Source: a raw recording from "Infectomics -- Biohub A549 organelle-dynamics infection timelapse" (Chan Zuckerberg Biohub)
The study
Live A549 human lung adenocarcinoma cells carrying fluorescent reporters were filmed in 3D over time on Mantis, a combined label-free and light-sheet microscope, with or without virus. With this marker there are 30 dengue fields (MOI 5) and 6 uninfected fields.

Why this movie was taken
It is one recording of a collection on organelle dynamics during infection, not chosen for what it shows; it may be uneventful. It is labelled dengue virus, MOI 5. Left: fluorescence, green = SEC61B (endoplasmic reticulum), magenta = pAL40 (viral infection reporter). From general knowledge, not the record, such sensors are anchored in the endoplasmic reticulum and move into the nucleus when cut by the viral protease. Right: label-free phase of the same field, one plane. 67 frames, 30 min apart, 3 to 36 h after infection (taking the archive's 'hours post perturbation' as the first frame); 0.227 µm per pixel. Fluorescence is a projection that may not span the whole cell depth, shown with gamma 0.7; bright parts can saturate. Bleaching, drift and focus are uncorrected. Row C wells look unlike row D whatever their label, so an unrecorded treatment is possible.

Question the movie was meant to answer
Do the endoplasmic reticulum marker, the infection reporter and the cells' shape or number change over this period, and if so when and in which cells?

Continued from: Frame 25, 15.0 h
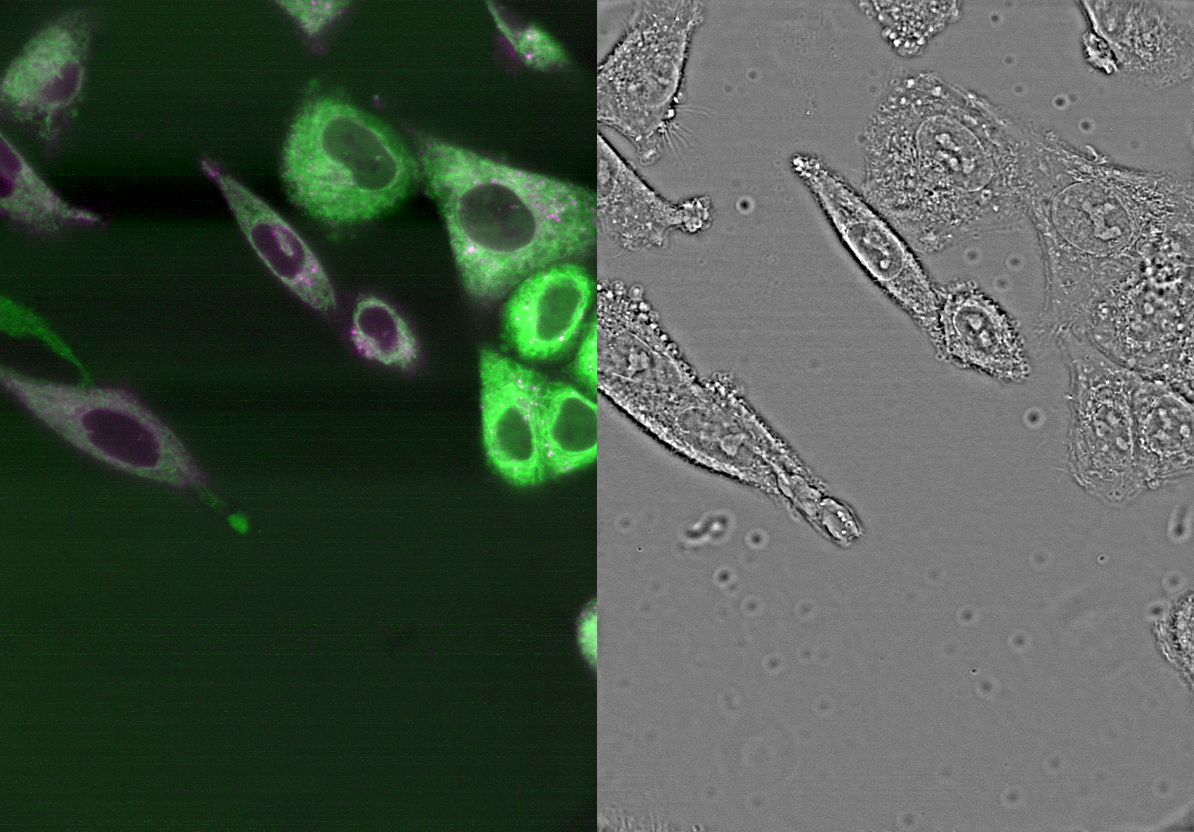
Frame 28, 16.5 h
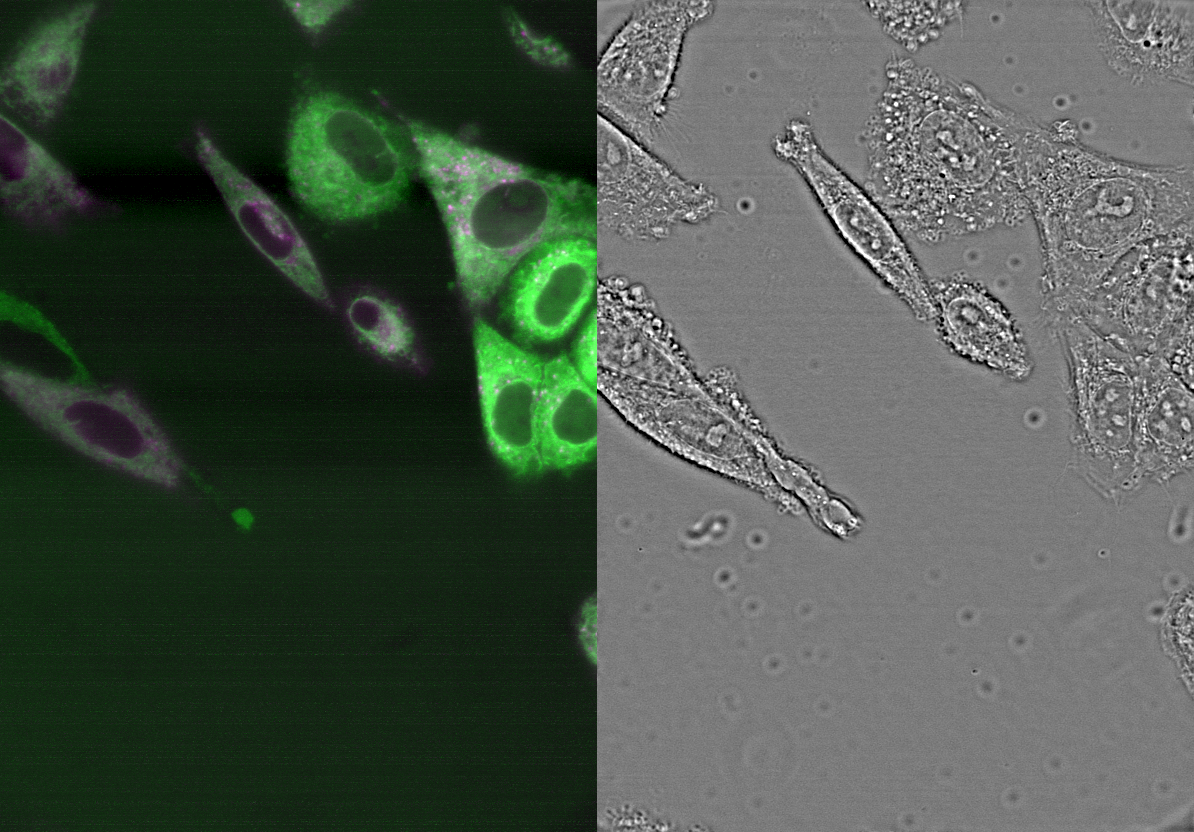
The younger cluster daughters are settling back into the sheet. The compact daughter from the first cluster division spreads steadily until it presses against the large neighbour above, its nucleus lengthening while SEC61B-marked ER stays layered around it. The pair below flattens along its shared border. Their nuclei still gain no clear reporter, and by 16.5 h they hold about as much as the nuclei of the elongated and lower reporter-rich cells, since every nucleus has dimmed since 3 h.

In the large cluster cell, reporter puncta gather in the corner facing the upper cell from 15.5 h. This is probably transport of lysosomes or aggregates rather than cleavage, since the nucleus does not brighten clearly.

The lower reporter-rich daughter polarises: its nucleus becomes smaller in outline and rounder, next to its sister, with ER massed behind it and a reporter-containing tail. The upper nucleus stays wrapped around its ER core, so that shape is persistent.

At the low-reporter cell's tip, the ER mass remains on a thin, stretched strand while the overlying reporter-rich cell pulls back at 16.0 h and then partly re-extends.

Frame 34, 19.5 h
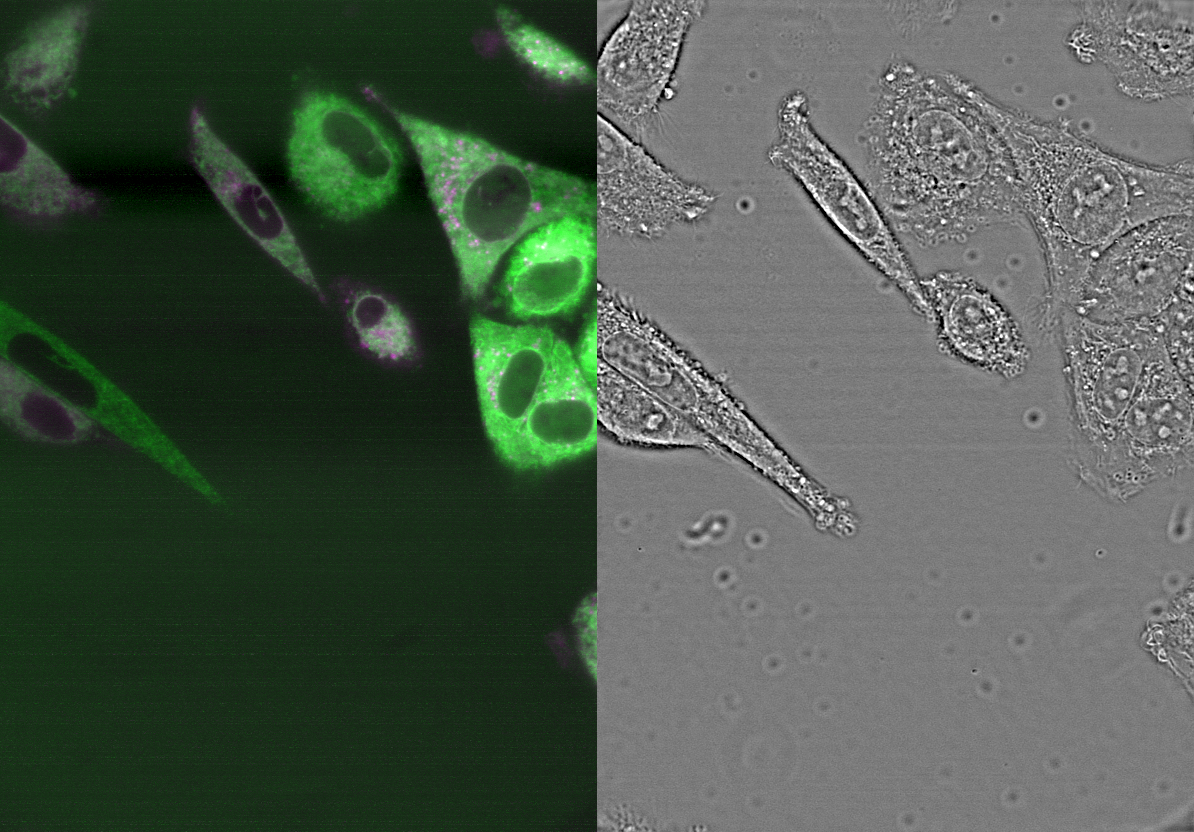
The low-reporter cell is refilling its long tip with ER as the overlying reporter-rich cell gives way. Until 17.5 h its SEC61B-marked mass hangs on a thin strand. The strand thickens at 18.0 h, becomes a broad arm by 18.5 h as the neighbour retreats, and by 19.0 h the terminal mass is gone. ER probably flowed in as pressure eased and cytoplasm widened, so the earlier loss was compression rather than permanent withdrawal. Its exposed long nucleus, crossed by SEC61B folds, holds little reporter.

The compact low-reporter daughter's nucleus bends around dense ER from 17.0 h, looks nearly pinched at 18.5 h, then returns to an oval by 19.5 h: another reversible indentation.

In the upper reporter-rich daughter, the ER core narrows to a thin, curved fold, which favours envelope infolding over a ring-shaped nucleus. Puncta persist in the large cluster cell and gather behind the lower daughter's nucleus, but low-reporter nuclei show no clear gain, so viral cleavage still has no new signature.

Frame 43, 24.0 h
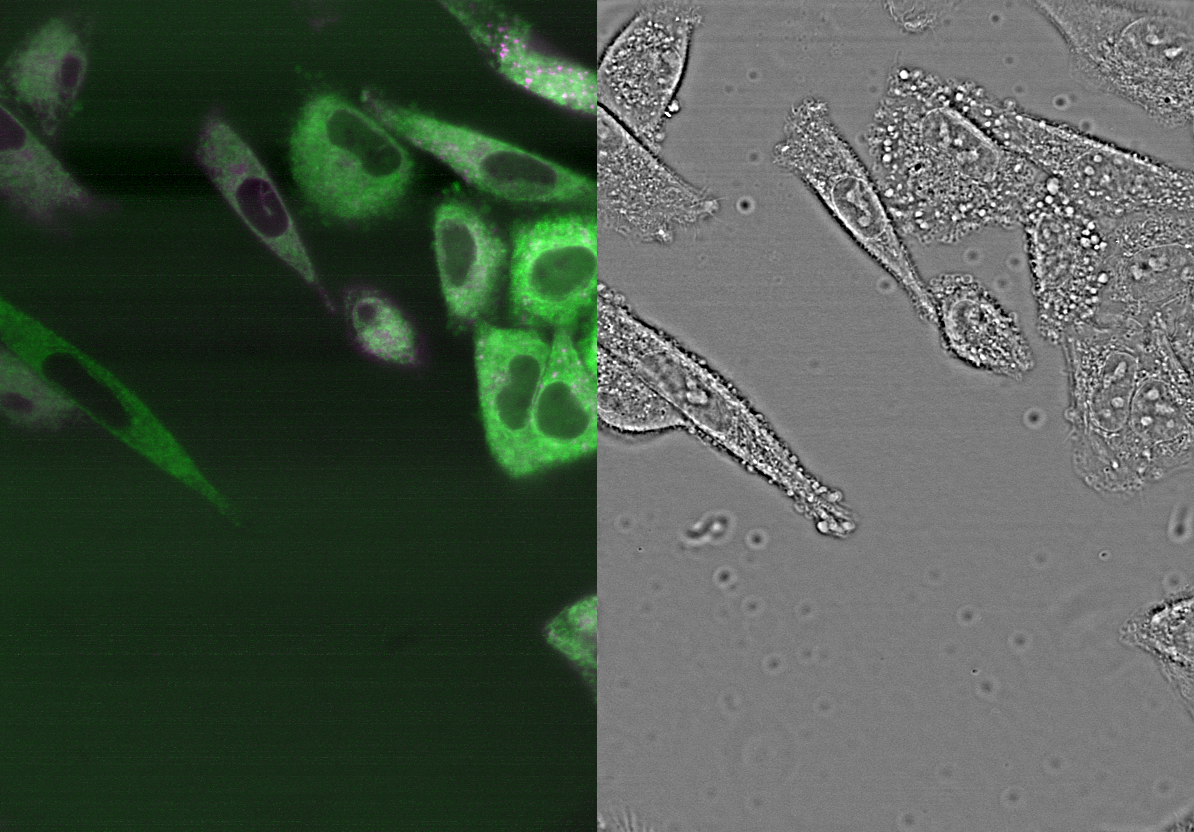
The puncta-rich large cluster cell completes mitosis. It has already contracted by 20.5 h, with SEC61B-marked ER around an irregular clearing that is poor in reporter too, and a small ER-containing remnant stays where its tip was attached. By 21.5 h it is two separate daughters, and by 22.0 h their nuclei have re-formed. The upper daughter has stretched back toward the old attachment site, again suggesting that retraction fibres guide re-spreading, while the smaller one settles into the gap below. Neither nucleus clearly gains reporter by 24.0 h. The mother's puncta are less conspicuous in the daughters, probably because they were partitioned and dispersed.

From 22.0 h, bright phase spheres appear over the smaller daughter and increase in the neighbouring upper cell. Lipid droplets, vacuoles or surface blebs could explain them. Uninfected cells of this series carry similar spheres and blebs at this age, so expression or imaging stress is a sufficient cause. That upper nucleus bends around a rounded ER patch, probably a perinuclear organelle cluster.

The upper reporter-rich daughter keeps its thin envelope fold. Viral cleavage still has no clear signature at 24 h.

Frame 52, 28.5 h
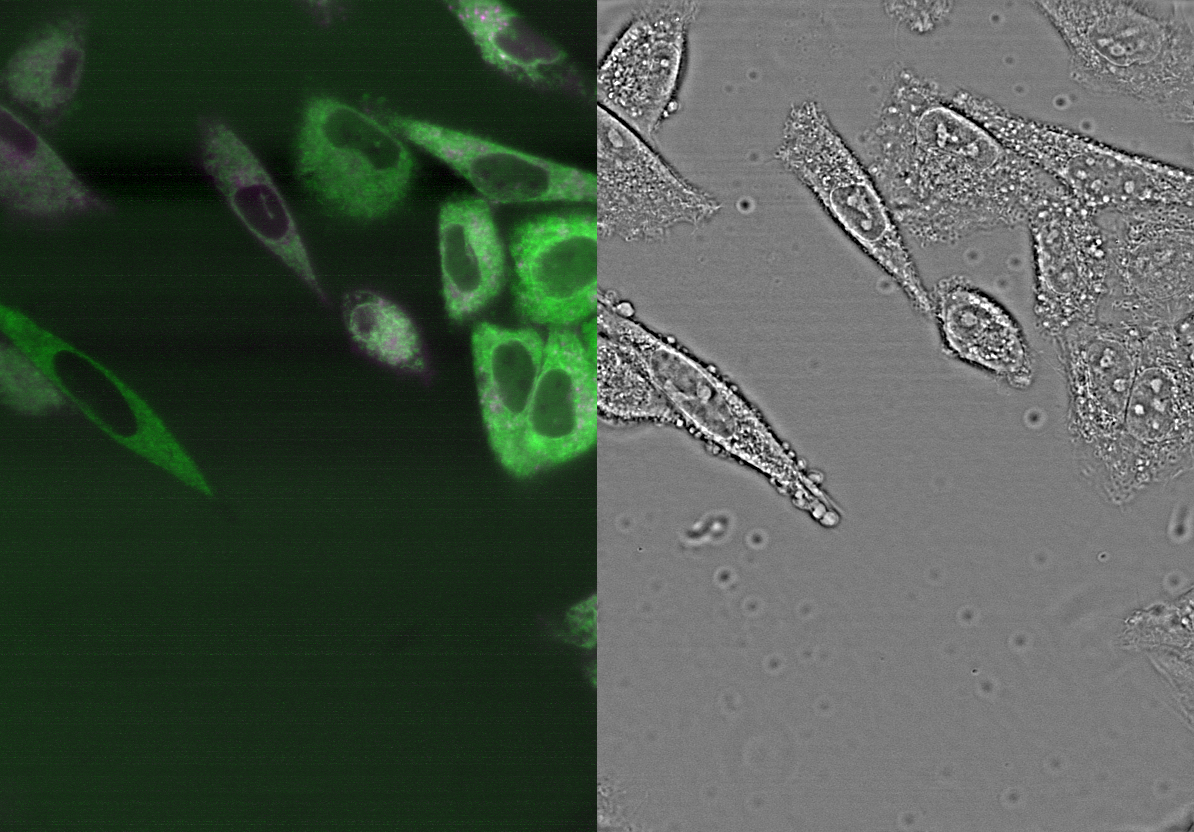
The upper cluster cell begins to lose its markers while the rest of the spread cluster holds its state. From 24.0 to 28.5 h its reporter falls by about 40% and SEC61B by about 25%, against less than 10% in the cells beside it. Lower expression, ER turnover or movement out of the projected depth could explain a loss confined to one cell. Its nucleus loses reporter too, the opposite of viral cleavage, and the other cluster nuclei show no obvious gain.

The puncta-rich cell at the upper edge contracts by 25.5 h, when phase shows two adjoining rounded bodies, then flattens from 26.0 h and shows an ER-bounded nucleus by 27.5 h. Division is likely, but the field edge hides too much to prove it.

The bright phase spheres over the smaller daughter and upper cell dip at 26.0 h, are back at 27.0 h and dip again, so they fluctuate rather than clear; small focus changes in this single plane may contribute. The daughter's nucleus indents at 25.5–26.0 h and recovers.

The long low-reporter cell draws back its tip while blebs gather along its edge, probably local cortical detachment during retraction. The reporter-rich sisters stay together: the upper keeps its envelope fold, while the lower repeatedly extends and withdraws an ER-poor tip.

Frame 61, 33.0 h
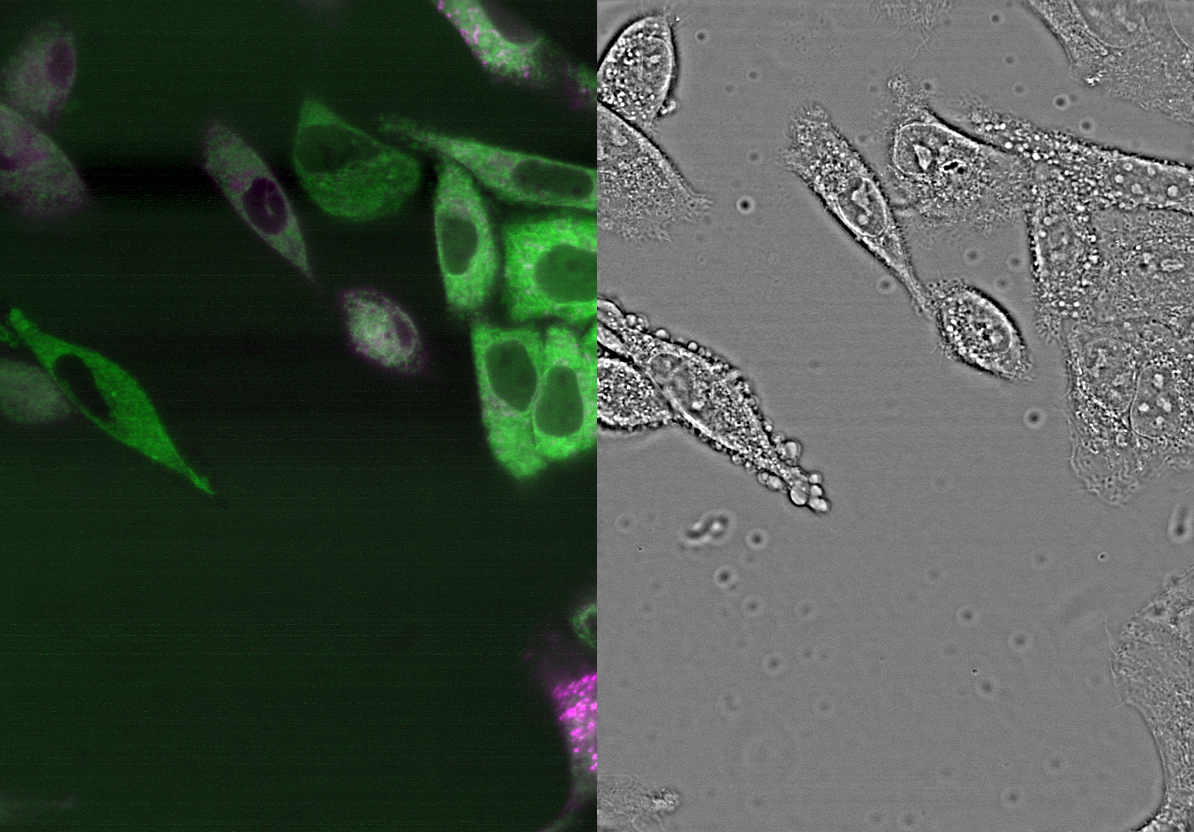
The upper cluster cell keeps losing both markers as it contracts to a sharper outline. Between 28.5 and 33.0 h its reporter falls by about 60% and SEC61B by about a third, while the cells beside it barely change. A faint ER network and nuclear envelope remain, so the cell has not collapsed; failing expression, ER loss or lifting away from the imaged depth could explain it. Its nucleus, like the other cluster nuclei, gains no clear reporter.

The lower reporter-rich sister is reorganising its internal axis without moving far. Its nucleus lies at the end facing its sister until 30.0 h, is hidden beneath dense ER by 31.0 h, and reappears at the opposite end by 32.0 h. The nucleus and the ER mass have thus swapped ends, probably through microtubule motors or actin flow, although cell rotation is possible.

The low-reporter cell widens around its nucleus while blebs enlarge along its edge and narrowing tip. SEC61B continues as a thin strand there, leaving most blebs ER-poor. Bright phase spheres also increase again over the upper-right cluster cells. Uninfected cells of this series bleb in the same way, so persistent cortical detachment or stress fits better than infection damage.

A broad, spread cell enters from the lower right by 31.0 h, packed with bright reporter puncta and weak in SEC61B. Lysosomal accumulation or aggregation is likely; its unseen history and the punctate pattern prevent calling it viral cleavage.

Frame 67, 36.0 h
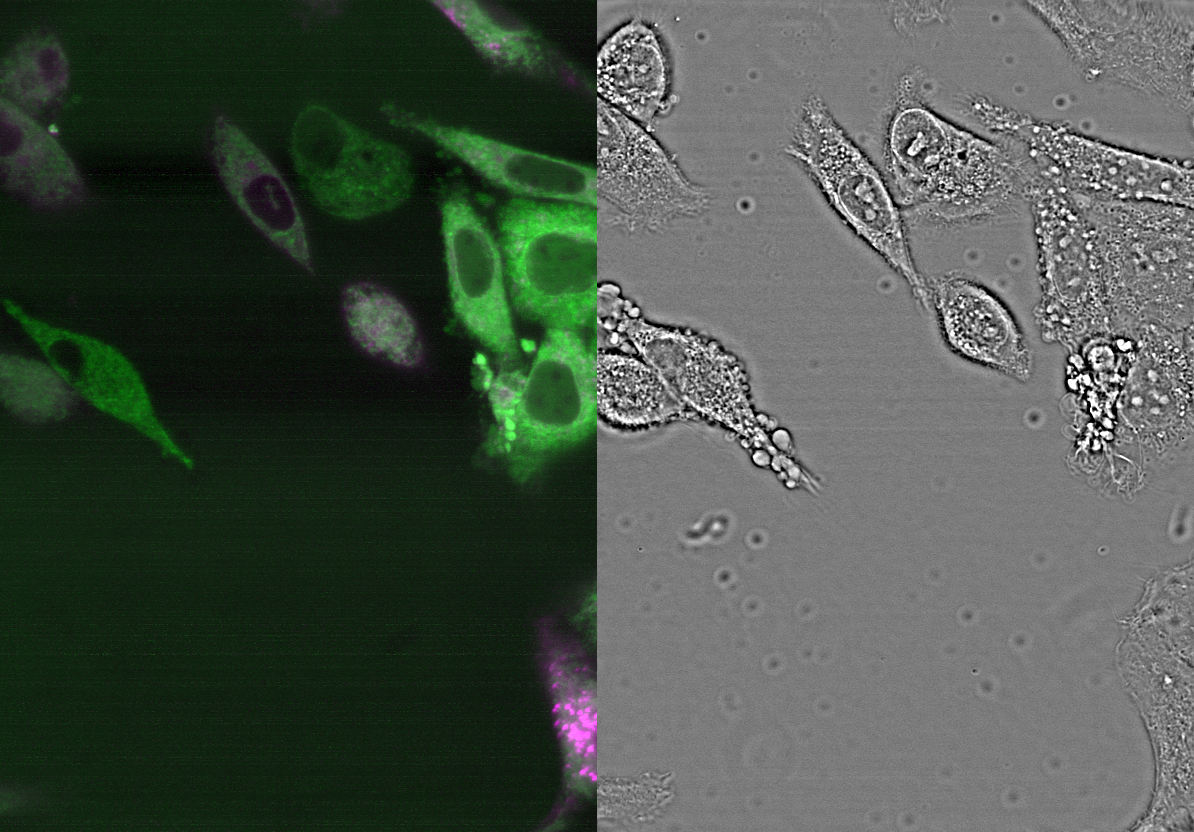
A second cluster cell collapses in apparent apoptosis. The left cell of the lower pair, probably a daughter of the earlier low-reporter division, is still spread with an intact oval nucleus at 34.5 h, yet by 35.0 h it is a knot of SEC61B-filled blebs around a shrunken core. Unlike in the first death, the nucleus was readable beforehand and showed no clear reporter gain, so protease activity did not visibly precede it; infection without detectable cleavage, or expression or imaging stress, remain possible. The neighbour above extends a pointed process toward the remnant by 35.5 h, and the surviving partner stays spread, with no clear engulfment.

The long low-reporter cell withdraws its blebbed tip onto retraction fibres without collapsing. The lower reporter-rich sister's nucleus is again hidden by ER but persists in phase, while the upper sister keeps its fold.

By 36 h, migration, division and two deaths dominate; no cell followed shows convincing new nuclear reporter accumulation.

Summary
SEC61B marks the ER and nuclear envelope of these A549 cells, the membranes dengue would use for translation and replication. Nuclear pAL40 should report viral protease cleavage. At 3 h nuclei already contain some reporter, but less than the cytoplasm, in narrow and cluster cells alike; two narrow cells stand out mainly because reporter is strong relative to SEC61B. From then on, cells mainly crawl, collide and divide. A reporter-rich cell is in apparent metaphase at 5.5 h and divided by 6.0 h; the smaller reporter-rich cell divides by 11.5 h. SEC61B-bright cluster cells divide by 12.5, 14.0 and 21.5 h, and a cell at the field edge probably divides at 25.5 h. ER moves into peripheral sheets and reporter is excluded from the chromosome region, then both re-form their interphase pattern in the daughters. Nuclei indent and mostly recover, and ER leaves and refills a long protrusion (16.5–19.0 h). Two cells collapse in apparent apoptosis, at 7.5 and 35.0 h. Both markers dim overall by about 60–70%, much as in uninfected fields, so bleaching probably explains most of it; one upper cluster cell fades far more, losing nearly all reporter by 36 h.

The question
No cell followed shows the signature of viral protease activity. In a dengue field from another well (D4), nuclei overtake the cytoplasm in reporter from about 10 h and are very bright by 14.5 h, so this assay can detect cleavage; a similar published reporter starts to move at about 8 h (PMC9640912). Here followed nuclei stay below their cytoplasm from 3 to 36 h, as in two uninfected fields (C2) and a dengue-labelled field of the same row (C3). Low or no infection, or an unrecorded treatment acting on row C, could explain this; infection without detectable cleavage is not excluded. Cell shape and number clearly change through migration, at least five divisions (5.5–21.5 h) and two apparent deaths (7.5, 35.0 h); cells crossing the field edge prevent a true growth count. ER changes follow mitosis, spreading, compression and blebbing, apart from the one fading cell (mainly 24–36 h), with no distinct viral remodelling. Blebs and phase spheres also occur in uninfected cells. Viral staining and the treatment record would be needed.

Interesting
1. The nuclear reporter is excluded where chromosomes gather at 5.5 h and returns to the daughter nuclei by 6.0 h. A soluble baseline pool, released at envelope breakdown and re-imported, would fit without any virus. I am fairly confident of the pattern, less of its cause. Test it with uninfected cells, a cleavage-resistant reporter and a protease inhibitor, measuring nuclear-to-ER ratios through division.

2. The upper reporter-rich sister keeps a SEC61B-marked nuclear fold from about 15 h to 36 h, while other nuclear indentations recover within hours. It may be a stable envelope infolding arising after mitosis. Persistence is clear; topology is uncertain. Full-depth imaging with lamin labelling, then electron microscopy, would resolve it.

3. The low-reporter cell's ER thins to a strand with a terminal mass (16.5 h), then refills the arm by 19.0 h as the overlying cell retreats. Compression may control ER entry into protrusions. I am moderately sure of the association. Test it by confining protrusions and perturbing microtubules or actomyosin.

